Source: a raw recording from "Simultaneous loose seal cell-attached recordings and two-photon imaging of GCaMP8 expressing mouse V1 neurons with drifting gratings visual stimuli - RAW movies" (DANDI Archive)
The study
The authors test jGCaMP8 calcium sensors in layer 2/3 neurons of mouse primary visual cortex. Sensors are delivered by AAV (synapsin promoter). In lightly anaesthetised mice, two-photon imaging is combined with a loose-seal pipette recording one neuron's action potentials, while full-field gratings drift before the opposite eye.

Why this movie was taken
It is one of many such recordings, made to compare fluorescence with spikes; it was not chosen for its content. Mouse 478407 (male), jGCaMP8f (brighter when calcium rises), about 123 µm deep. Top panel: fluorescence. Bottom: dF/F in the same field, against each pixel's 25th percentile in this clip, black -11.2% to white +46.1%; dim pixels damped. The caption places the recorded putative pyramidal neuron about 47% from the left and 48% from the top of each panel. Pixels 0.42 µm. Clip 0-32.8 s, 201 frames, each averaging 20 raw frames (122 Hz), so about 0.16 s; faster changes are blurred. Smoothed; no motion or bleaching correction. Gratings (0.05 cycles/degree, 1 Hz): 270° 1.8-3.8 s, 360° 5.8-7.8, 135° 9.8-11.8, 180° 13.8-15.8, 225° 17.8-19.8, 180° 21.8-23.8, 25.8-27.8 and 29.8-31.8.

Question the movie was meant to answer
Does fluorescence of cell bodies or neuropil change during the recording, where, and how does any change relate in time to the gratings and to the recorded neuron's spiking?

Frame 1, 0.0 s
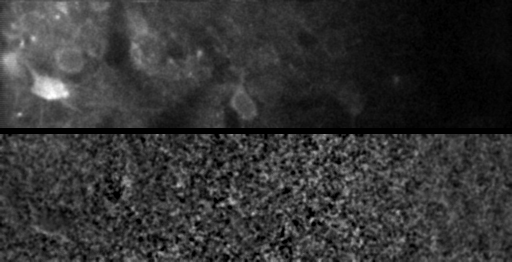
Layer 2/3 of primary visual cortex is at rest here, 1.8 s before the first grating. Synapsin-driven jGCaMP8f labels neuronal cell bodies and the neuropil, the felt of dendrites and axons around them. Each action potential normally opens voltage-gated calcium channels; calcium binds the sensor, which brightens within milliseconds and then dims as calcium is buffered and pumped out. Many of these neurons fire selectively for orientation or direction, so the changing gratings should recruit different cells, while the pipette reports one cell's spikes.

Several neurons show rim-bright somata with dimmer centres, as expected when the sensor is kept out of the nucleus. A pear-shaped neuron near mid-field extends a process from its tapered end toward the recorded neuron's stated position, but its soma lies about 16 µm away, so it is probably a different cell. One far brighter neuron with a filled soma probably expresses more sensor or has high resting calcium. The dark band between labelled areas is probably a blood vessel; its oblique limb, which tapers toward the stated site, could instead be the shadow of the recording pipette. The dim opposite side gives little signal to judge activity by.

No soma or neuropil patch stands out in dF/F; the grain is mostly photon noise, and the faint line along the brightest cell may be slight movement. The frame gives no evidence of spiking, though isolated spikes could be missed.

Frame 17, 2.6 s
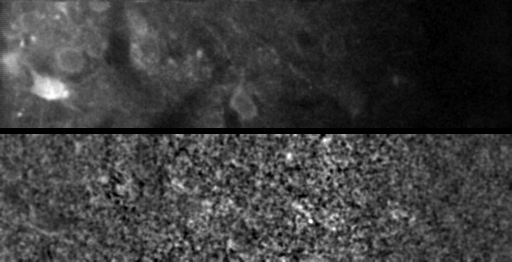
The visual cortex is probably starting to respond to the first grating (270°), mainly in its neuropil rather than its cell bodies. Mid-field neuropil dF/F climbs from about 2% before onset to 6-7% at 2.5-2.6 s, 0.7-0.8 s into the drift, and the rise spreads across the field. A thin oblique neurite beyond the pear-shaped neuron now stands out in both fluorescence and dF/F, with a separate bright spot nearer the top edge. None of this was evident at rest or at 2.1 s, 0.3 s after onset.

Calcium entering active axons and their boutons, or a dendrite, could produce such a thin, patchy rise without any visible soma firing. The delay could reflect the grating's 1 Hz cycle, since many neurons fire only as a bar of the right contrast crosses their receptive field. The neurite is thin enough that a slight focus shift could also reveal it.

The pear-shaped neuron and the brightest cell show no clear soma-wide rise, and nothing stands out at the recorded neuron's stated position. That agrees with the pipette, which detected no action potential.

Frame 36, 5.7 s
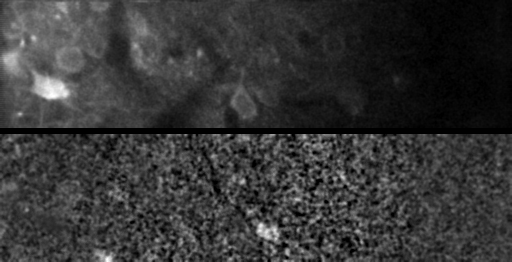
Several neurons fire almost together in the blank before the 360° grating, so this is spontaneous activity, probably set off by shared synaptic drive. A cell cut off by the lower border is active from 4.9 s to about 5.7 s. At 5.4-5.6 s it is joined by the neuron beside the pear-shaped cell and by a ring-shaped neuron near the brightest cell, whose rim rises first and whose soma then fills at about 20% dF/F. A forked neurite at the field edge lights up at 5.6 s. Under general anaesthesia layer 2/3 neurons tend to fire in such synchrony (PMC4830828), though one coincidence cannot prove a network event.

Earlier, the response to 270° strengthens. Neuropil reaches 9-10% at 3.6-3.8 s as the drift ends, then halves by 4.1 s. A punctum above a faint cell on the dim side brightens repeatedly between 2.8 and 3.9 s, probably a bouton or piece of dendrite, with a further rise in the blank near 5.1 s. The oblique neurite follows a similar course, strong at 3.6-3.9 s and weaker afterwards.

The pear-shaped soma and the stated recording site show no clear transient, and the pipette detected no spike, so these bursts belong to other cells.

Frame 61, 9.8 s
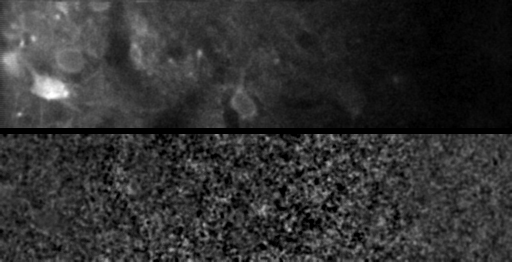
The neuron beside the pear-shaped cell has probably cleared its calcium. Its soma patch falls by half at 5.9 s and is gone by 6.2-6.4 s, as expected after a brief burst with this fast sensor, and it does not reappear during the 360° grating, which supports spontaneous firing. The lower-border cell follows the same course and is back near baseline by 6.4 s. A patch at that border at 6.4 s lies about 10 µm farther along, so a different cell or process is probably briefly active there.

The neuropil does not respond to 360°: dF/F averages about 4% during the drift, no higher than just before it. After offset it sinks to about 1% by 9 s.

Near the grating's end, a long thin neurite between the brightest cell and the vessel stands out in both fluorescence and dF/F at 7.9 s only. It could be a dendrite or axon carrying calcium, but a line along one edge of the brightest cell at the same time points to movement, which could also reveal it. Small spots beyond the pear-shaped neuron at 8.5 s, perhaps boutons, vanish by 9.2 s, and a punctum flashes there at 9.3 s.

The pear-shaped neuron and the stated recording site show no clear transient, in keeping with the pipette's silence.

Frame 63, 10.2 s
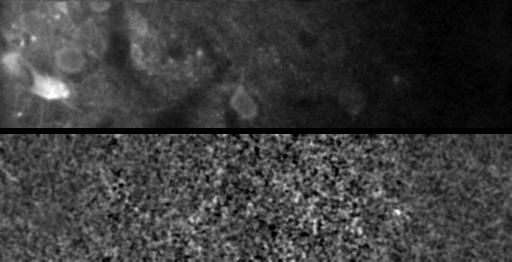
The visual cortex begins a broad response to the 135° grating, carried by neuropil with no cell body clearly joining in. Mid-field neuropil dF/F lay at 0-3% over the previous second and reaches about 6% at 10.2 s, 0.4 s into the drift, more than its usual change between neighbouring frames. Many axons and dendrites each gaining a little calcium would produce this. The tissue may also be moving slightly in depth: the pear-shaped neuron's process fades while its soma looks more evenly filled, and a faint rounded cell body on the dim side becomes easier to see with no matching soma-shaped rise in dF/F.

The most distinct local change is the punctum above that faint cell, clearly brighter in dF/F at 10.2 s than at 9.8 s. It brightened during the 270° grating too, so it may be a visually driven bouton or piece of dendrite.

No transient marks the pear-shaped soma or the stated recording site, and the pipette detected no action potential.

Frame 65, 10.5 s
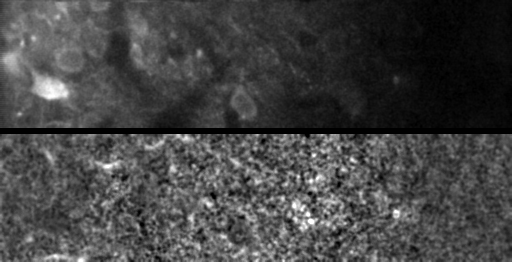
The neuropil is now responding strongly to the 135° grating: mid-field dF/F reaches about 11% at 10.3-10.5 s, 0.5-0.7 s into the drift, its largest rise so far. The rise covers both sides of the vessel, while the tissue shifts sideways by barely a tenth of a micrometre, so summed calcium entry into many axons and dendrites is a better explanation than displacement. In mouse V1, grating responses of the neuropil are known to be more reliable than those of nearby cell bodies (PMC5519560).

A short string of boutons or a piece of dendrite between the pear-shaped neuron and the faint cell gains calcium within this rise. A small streak and spot at 10.3 s become a cluster of bright puncta at 10.5 s, while fine beads lie along an oblique line at about the same place in fluorescence. A beaded rise without a soma-sized one suits an active axon.

Thin bright arcs around brighter cells near the upper and lower edges suggest a small focus change as well. The punctum above the faint cell has stayed bright since 10.2 s, so it is more than one-frame noise.

The pear-shaped soma rises only as much as neuropil contamination would give, and nothing stands out at the stated recording site, where the pipette detected no spike.

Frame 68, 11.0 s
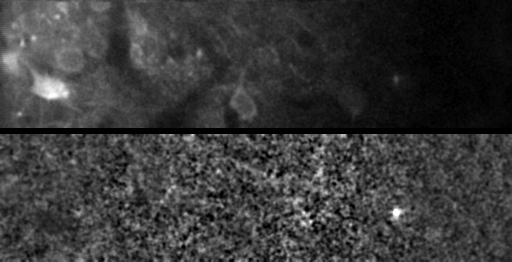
The neuropil response to 135° is fading while the grating still drifts: dF/F falls from about 11% at 10.5 s to 5% at 11.0 s, 1.2 s after onset. Firing grouped around one part of the 1 Hz grating cycle, or adaptation, could end it early.

The beaded neurite between the pear-shaped neuron and the faint cell probably carried a brief calcium rise with it. Its puncta stay bright along an oblique line through 10.8 s and have mostly faded by 11.0 s. They outlast most of the edge arcs, which strengthens the case for an active axon or dendrite. Focus may still be changing, since the pear-shaped neuron's process and nearby thin neurites look sharper at 11.0 s.

The punctum above the faint cell does not fade with the neuropil: it holds at about 40% dF/F from 10.7 to 11.0 s. Staying high for about 0.8 s with this fast sensor would need repeated firing or sustained calcium entry, if it is not a lasting focus shift.

The pear-shaped neuron shows only a one-frame spot at its base at 10.7 s. Neither its soma nor the stated recording site shows a clear transient.

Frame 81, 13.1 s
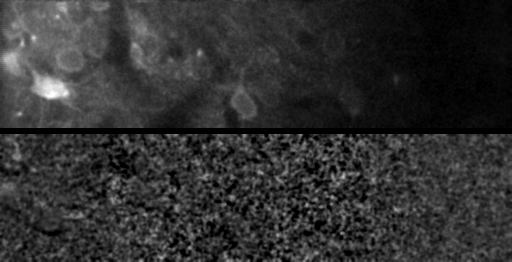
Visual cortex settles toward baseline after the 135° grating ends at 11.8 s, with no cell body showing a clear calcium transient. Neuropil dF/F stays near 4-6% to the end of the drift and is about 0% by 13.1 s. The punctum above the faint cell, probably a bouton or piece of dendrite, dips at 11.3 s, is bright again at 11.5-11.6 s, and flickers on until 12.0 s, just after offset, before returning to baseline. That interruption corrects my suggestion of sustained calcium entry: separate calcium events fit better, as does a structure slipping in and out of focus. It was also active during 270°, hardly rose during 360°, and had a brief rise in the blank at 5.1 s, so it is probably driven by gratings without being silent between them.

Two other puncta brighten briefly after the drift, one beyond the pear-shaped neuron's process at 12.1 s and one toward the vessel at 12.5 s. They could be brief spontaneous synaptic or axonal calcium events.

At 13.1 s paired bright and dark edges at the brightest cell indicate movement rather than activity. Neither the pear-shaped soma nor the recording site shows a transient, in keeping with the pipette's silence.

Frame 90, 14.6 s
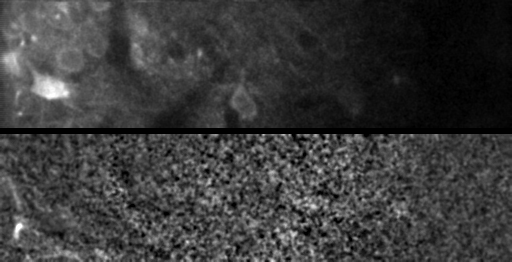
Mid-field neuropil is probably responding to the 180° grating, as many axons and dendrites each gain a little calcium. Its dF/F stays at 0-1% through 14.1 s, then rises broadly to 4% at 14.4 s and 6% at 14.6 s, 0.6-0.8 s into the drift, similar to the delay seen with the first grating. The rise begins while the pear-shaped neuron is still sharp, so defocus alone explains it less well. The punctum above the faint cell also brightens at 14.4 s and weakens by 14.6 s. This strengthens a grating-related explanation, though not direction selectivity.

At 14.6 s a hooked neurite beside the brightest cell suddenly appears in both fluorescence and dF/F. It could be carrying a calcium transient, but a lower-edge arc appears as the pear-shaped neuron's rim and process soften, so tissue moving in depth is at least as likely.

No clear soma-wide transient marks the pear-shaped neuron or the recording site, which agrees with the pipette: it detected no action potential.

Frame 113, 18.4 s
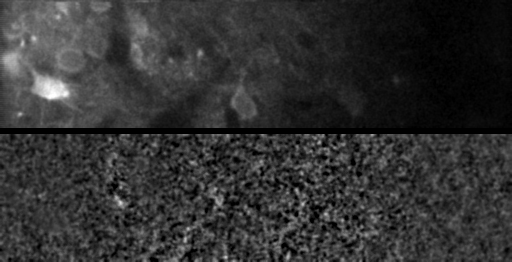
Mid-field neuropil responds convincingly to the 180° grating as the drift continues: dF/F climbs to about 10% at 15.3 s, 1.5 s after onset, and halves to 5% by 15.9 s, just after offset. Puncta already visible in fluorescence brighten with it, two in the vessel-side cluster at 15.1-15.4 s and the familiar one above the faint cell, so they are probably boutons or bits of dendrite taking in calcium. The hooked neurite is gone by 15.3 s, too brief to separate activity from movement.

During the blank, the neuron beside the pear-shaped cell fires spontaneously for longer than at 5.7 s. Its soma rises at 16.4-16.6 s, stays up, climbs to a peak of about 30% at 17.2-17.4 s, then falls to half by 17.7 s and is gone by 18.4 s. Two steps spread over a second suggest repeated or accelerating firing rather than one short burst. A thin neurite nearby lights up at 17.4 s with the peak, perhaps an axon or dendrite. A patch beside the brightest cell at 16.4 s is less certain.

At 18.4 s, 0.6 s into 225°, no broad rise has appeared. The pear-shaped soma and stated recording site show no clear transient.

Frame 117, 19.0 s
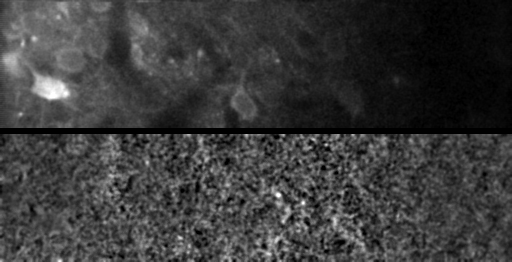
A few small processes gain calcium during the 225° grating, but the neuropil as a whole has not clearly responded. Mid-field dF/F dips to about 1% at 18.4-18.5 s and is back to about 5% at 19.0 s, 1.2 s into the drift, no higher than it stood in the blank just before onset. Compared with the first 180° grating the drive is weak or absent; this direction may recruit fewer local axons, or the network may be less responsive at this moment, and one trial cannot tell.

Beyond the pear-shaped neuron's process, two puncta and a short streak appear together in dF/F at 19.0 s. The brighter punctum also newly stands out in fluorescence, beside a faint rounded outline; it flashed at the same place at 9.3 and 12.1 s, in a blank each time, so its flash now may owe nothing to the grating. A branch with boutons, or a stretch of dendrite, could produce this grouping. They have lasted only one frame, and that outline has become less distinct since 18.4 s, so a focus shift may contribute.

The pear-shaped soma and stated recording site show no clear transient, and the pipette detected no spike.

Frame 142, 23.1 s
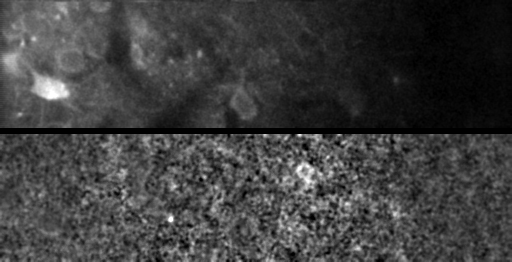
The brightest neuron fires spontaneously between gratings. At 20.8 s, about 1 s after the 225° drift ended, its soma rim jumps by about 30% dF/F in one frame and at least four of its processes light up along their length, as expected when spikes invade the dendrites. At 21.0 s the dendrites have faded and the soma is more evenly filled; by 21.2 s only a weak disc remains, with a small residue afterwards. A cell at the upper field border and a punctum in the vessel-side cluster peak one frame later, at 21.0 s, and neuropil rises to about 7%. Shared synaptic drive, such as the up-states known under light anaesthesia, could recruit them together.

Another neuron, beyond the pear-shaped cell toward the upper edge, fires during gratings. Its ring is bright at 19.4-19.5 s in 225°, gone by 19.8 s, and bright again at 22.3 and 23.1 s in 180°. Two peaks 0.8 s apart would suit the 1 Hz grating cycle. The neuropil rises to about 8% at 23.1 s.

Both neurons lie off the stated recording site, where there is no transient and the pipette detected no spike.

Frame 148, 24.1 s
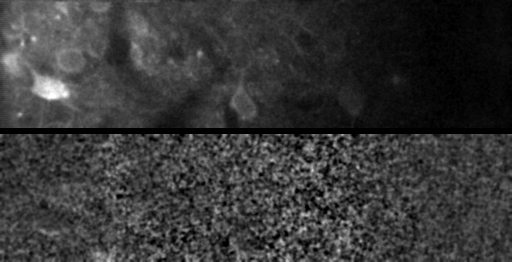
The neuron toward the upper edge has probably stopped firing and is clearing its calcium before the 180° grating ends at 23.8 s. Its ring weakens at 23.3 s, is only a faint haze at 23.5 s and is lost in the grain by 23.8 s, which suits buffering and extrusion followed by a fast sensor. Firing therefore seems confined to part of the drift, which fits a response to particular phases of the grating; a spontaneous burst is not excluded.

Two puncta follow their own courses. The one in the vessel-side cluster stays bright through 23.3 s, then fades. The one above the faint cell peaks at 23.3 s, 1.5 s after onset, matching its rise at 15.3 s in the first 180° grating. That repeat strengthens the case for a visually driven bouton or dendrite, but movement at 23.5 s weakens its stretched shape then as evidence.

By 24.1 s the neuropil is lower. A patch at the lower border is new and may be the earlier cut-off cell. The pear-shaped soma and the stated recording site remain without a clear transient.

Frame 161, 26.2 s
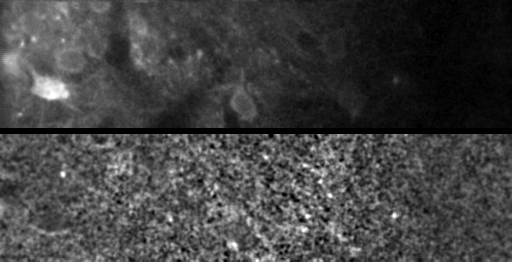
The neuron toward the upper edge fires again, this time in the blank. Its soma jumps to about 30% dF/F at 25.1 s, as large as during the 225° and 180° gratings, and is mostly gone by 25.3 s, 0.5 s before the next onset. This single sharp event shows that the cell also fires spontaneously, which weakens the case that its earlier events were visual responses.

The neuropil is entering another phase of raised activity, but the 180° grating did not start it. Mid-field dF/F is low from 24.4 to 25.3 s, reaches 6-7% by 25.6-25.7 s, before onset at 25.8 s, and about 10% at 26.2 s. Spontaneous drive probably contributes, perhaps with a visual response on top; a softened rim on the pear-shaped neuron shows slight movement too.

At 26.2 s, several puncta form an oblique string beyond the pear-shaped neuron, perhaps boutons of one axon, though in one frame only. The punctum above the faint cell brightens again, 0.4 s into a third 180° grating, which supports a visual drive. A punctum beyond the pear-shaped neuron flashes in the blank at 24.8 s, a probable spontaneous event.

The pear-shaped soma and the stated site show no clear transient, and the pipette detected no spike.

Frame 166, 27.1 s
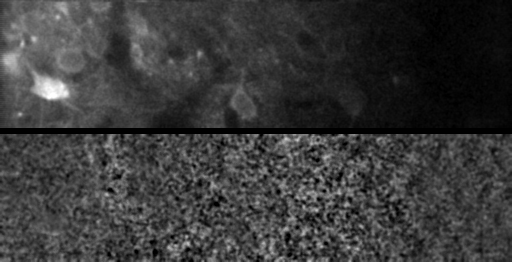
The neuropil is losing its calcium rise while the 180° grating still drifts, so this peak was brief. Mid-field dF/F is 9-10% at 26.2 and 26.4 s but only 5-6% by 26.9 and 27.1 s, 1.3 s after onset. Input grouped around one grating phase could do this, but the rise began before the drift, so a spontaneous episode fits as well.

The string of puncta is gone by 26.4 s. The punctum above the faint cell falls from its peak but stays slightly raised, near 10%, until 26.7 s. Its peak comes earlier in the drift than the 1.5 s seen twice before, so if it is visually driven its timing varies from trial to trial. Two other puncta brighten together only at 26.9 s, perhaps neighbouring boutons.

The brightest neuron rises faintly across its soma at 26.6 s, then shows mainly an edge line, so a few spikes or movement could be responsible. An arc beside the pear-shaped neuron at 26.4 s, with no soma rise, suggests displacement. Nothing marks firing there or at the recording site, in keeping with the pipette's silence.

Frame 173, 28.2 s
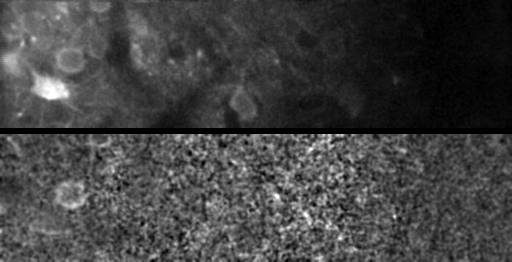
The brightest neuron fires near the end of the 180° grating. At 27.6 s, 1.8 s into the drift, dF/F outlines its whole soma and several processes; at 27.7 s the soma peaks at about 36% with the processes still lit; by 27.9 s, just after offset, a weaker, even rise fills the soma, and little remains by 28.2 s. Rim and dendrites first, then a filled soma, repeats its 20.8 s event. The size of the rise and the lit dendrites make refocusing an unlikely cause. It had fired in a blank before, so the grating need not have driven it.

As the grating ends, other cells join. The lower-border cell is bright at 28.0 s. The ring-shaped neuron near the brightest cell rises to 13% at 28.0 s and becomes a clear ring at 20% at 28.2 s, while the brightest cell dims, so this is very probably spiking rather than a focus change. Neuropil rises to about 10%. This succession resembles the clustered firing before the 360° grating.

The punctum above the faint cell brightens at 27.4-27.6 s, 1.6-1.8 s after onset, again within the drift. The pear-shaped soma and stated recording site show no clear transient.

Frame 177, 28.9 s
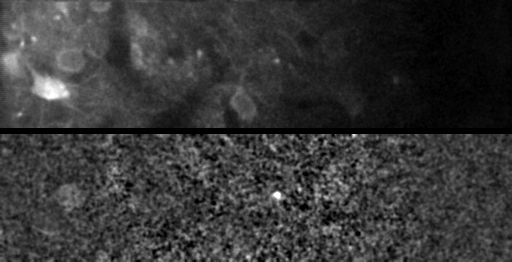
The ring-shaped neuron near the brightest cell very probably fires a burst of spikes during the blank, 0.2-0.6 s after the 180° grating ends. Its dF/F ring strengthens from 28.2 s to about 36% at 28.4 s, and its fluorescent rim brightens too, while the pear-shaped neuron and brightest cell change little. The neuropil is also raised, at 9-10% from 28.2 to 28.5 s, although no grating is drifting, so a spontaneous network episode is likely; a late response to grating offset is possible.

Calcium then falls: the soma is down to 17-19% at 28.5-28.7 s, now evenly filled rather than ring-shaped, and to about 10% by 28.9 s as the neuropil settles to 4%. Thin neurites around it light up only at 28.5 s; they could be processes of other active neurons, or come into view through a small depth shift.

A punctum beyond the pear-shaped neuron's process, weaker at 28.2 s, flashes brightly at 28.9 s, perhaps a bouton or spine. Another beside that neuron's base brightens at 28.5-28.7 s. Neither the pear-shaped soma nor the stated recording site shows a clear transient.

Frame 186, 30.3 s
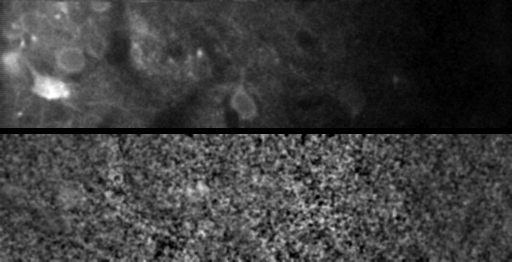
The ring-shaped neuron fires a second, stronger burst between gratings. Its dF/F is low at 29.2 s, then jumps in one frame to 56% in the cytoplasmic rim at 29.4 s, against 39% in the earlier burst, as two processes light up from its upper pole, probably dendrites invaded by back-propagating spikes. Its neighbours hardly change, so refocusing is an implausible cause. Onset precedes the 29.8 s grating by at least 0.4 s and trails the last by about 1.5 s, so this burst is probably spontaneous, which weakens the offset-response alternative for 28.4 s.

The soma centre lags its rim: 36% against 56% at 29.4 s, nearly equal at 29.5 s, then 30% against 21% at 29.7 s and 20% against 14% at 29.8 s. Nuclear calcium rising and falling after the cytoplasm would do this, as described in cultured hippocampal neurons (PMC9795003), though out-of-focus cytoplasm could also fill the centre. A rise of about 11% remains at 30.3 s. The processes clear sooner.

By 30.3 s, 0.5 s into 180°, two vessel-side puncta rise by about 20% and neuropil is at 8%, up from 4-5% in the blank, a weak response at best. The pear-shaped soma and the recording site show no clear transient.

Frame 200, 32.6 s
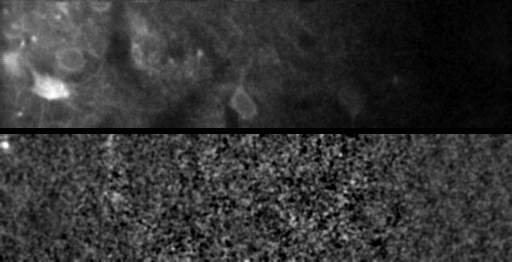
The last 180° grating brings only a weak neuropil response, and no cell body fires a clear burst. Mid-field dF/F runs at 6-8% for much of the drift against about 4-5% in the blank before it, then drops to 4-5% after offset. The punctum above the faint cell rises at 30.5 s and is slightly raised again around 31.2-31.8 s, so this fourth 180° trial still fits a weak visual drive. The vessel-side puncta are back down by 30.7 s.

Activity returns in the blank: at 32.3-32.5 s neuropil reaches 8-9%, as high as at any time in the drift, and at 32.5 s two long neurites near the brightest cell stand out in dF/F together with a patch beside the base of the pear-shaped neuron. Axons or dendrites carrying a spontaneous network event could do this; a focus shift may add to it. By 32.6 s the neuropil has fallen to 2%, and a compact spot at the field's upper corner is bright, perhaps a bouton or cut-off process.

The ring-shaped neuron completes its recovery, its calcium near baseline by 32.6 s. A raised line along the vessel border, longest at 31.8 s, probably reflects tissue or vessel-wall movement.

The pear-shaped soma and the recording site never showed a clear transient, in keeping with a recorded neuron in which no action potential was detected.

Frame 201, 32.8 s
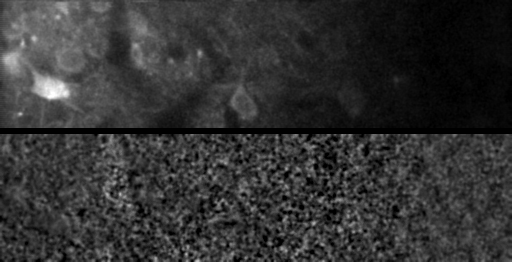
The network is quiet 1.0 s after the last grating, with no soma or neuropil patch showing a calcium transient. The corner spot has vanished within one frame, so it was a very brief event or a structure passing through focus. A thin side process appears at the pear-shaped neuron's apex with only a faint dF/F streak, probably refocusing.

The ring-shaped neuron's centre looks more filled again without a dF/F rise, so its resting appearance alone says little about nuclear calcium; the lag of its centre behind its rim during the bursts is better evidence.

Overall, the strongest somatic transient, the ring-shaped neuron's burst at 29.4 s, began between gratings, as did most somatic events here, so firing of these cells was largely spontaneous. Neuropil rose clearly during the 270°, 135° and first 180° gratings but little or not at all during 360°, 225° and the second 180°, so visual drive is likely but unreliable. The pipette detected no action potential in the recorded neuron, and its stated site showed no clear transient: calcium and spikes agree only in being silent, so this clip cannot say how fluorescence scales with spikes.

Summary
Layer 2/3 neurons turn spikes into brief calcium rises: each spike opens calcium channels, jGCaMP8f brightens, and buffering and pumping then return it to baseline. The neuropil reports the summed calcium of many axons and dendrites. At 0 s the field was quiet. Neuropil rose broadly during 270°, 135° (the largest, about 11% at 10.3-10.5 s) and the first 180° (about 10% at 15.3 s), weakly during the last two 180° gratings, and not clearly during 360°, 225° or the second 180°. It also rose in blanks (20.8-21.0, 28.2-28.7, 32.3-32.5 s).

Few cell bodies fired, most of them between gratings. At 5.4-5.6 s a lower-border cell, the neuron beside the pear-shaped cell and the ring-shaped neuron were active together. The neuron beside the pear-shaped cell fired again at 16.4-17.7 s. The brightest neuron fired at 20.8 s and, late in a 180° grating, at 27.6-27.7 s, each time with its dendrites lit. The ring-shaped neuron burst at 28.4 s and more strongly at 29.4 s. A neuron toward the upper edge fired during gratings at 19.4, 22.3 and 23.1 s but also in a blank at 25.1 s. The network was quiet at 32.8 s. Sideways movement stayed below about 0.15 µm; small focus changes remain a rival for thin neurites and arcs, not for the somatic transients.

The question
Fluorescence clearly changes in cell bodies and neuropil. The large somatic transients mostly begin in blanks (5.4, 16.4, 20.8, 28.0, 29.4 s), so they are probably spontaneous; the upper-edge neuron is the best somatic candidate for a visual response, but its blank event at 25.1 s weakens that. Neuropil is the better visual signal: it rises 0.4-0.8 s after onset by about 5-6 percentage points during 270°, 135° and the first 180°, across the whole labelled field. Identical 180° gratings gave rises from about 6 points to none, and one began before its grating (25.4 s), so visual drive is likely but unreliable. The recorded neuron fired no detected action potential in this clip, and its stated site, like the pear-shaped soma, showed no clear transient. The two agree in silence; the bursts seen elsewhere belong to other cells. How fluorescence scales with spikes cannot be read from this clip.

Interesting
1. Groups of neurons fired within fractions of a second of each other in blanks (5.4-5.6, 20.8-21.0 s) or in succession around a grating's end (27.6-28.4 s), and neuropil rose with the later two. Shared drive in up-state-like episodes could explain this; synchrony under general anaesthesia is known in barrel cortex (PMC4830828). Confidence is moderate, with few cells. Longer blank recordings at the full 122 Hz with a local field potential would test it.

2. In bursts of the ring-shaped neuron (5.4, 28.4, 29.4 s) and the brightest neuron (20.8, 27.6 s), rim or dendrites rose first and the soma centre filled later; at 29.4-29.8 s the centre clearly peaked and decayed after the rim. Nuclear calcium lagging behind cytoplasm, as in cultured hippocampal neurons (PMC9795003), fits. Confidence is moderate, because out-of-focus cytoplasm could contribute. A nucleus-targeted sensor and volumetric imaging would separate them.

3. The punctum above the faint cell was brighter than in the preceding blank in seven of eight gratings, most strongly during 135° (10.2-12.0 s), with flickers in blanks. It may be a visually driven bouton or dendritic segment; confidence is moderate, given its variable timing. Many randomised trials with motion correction and a calcium-insensitive red marker would test this.

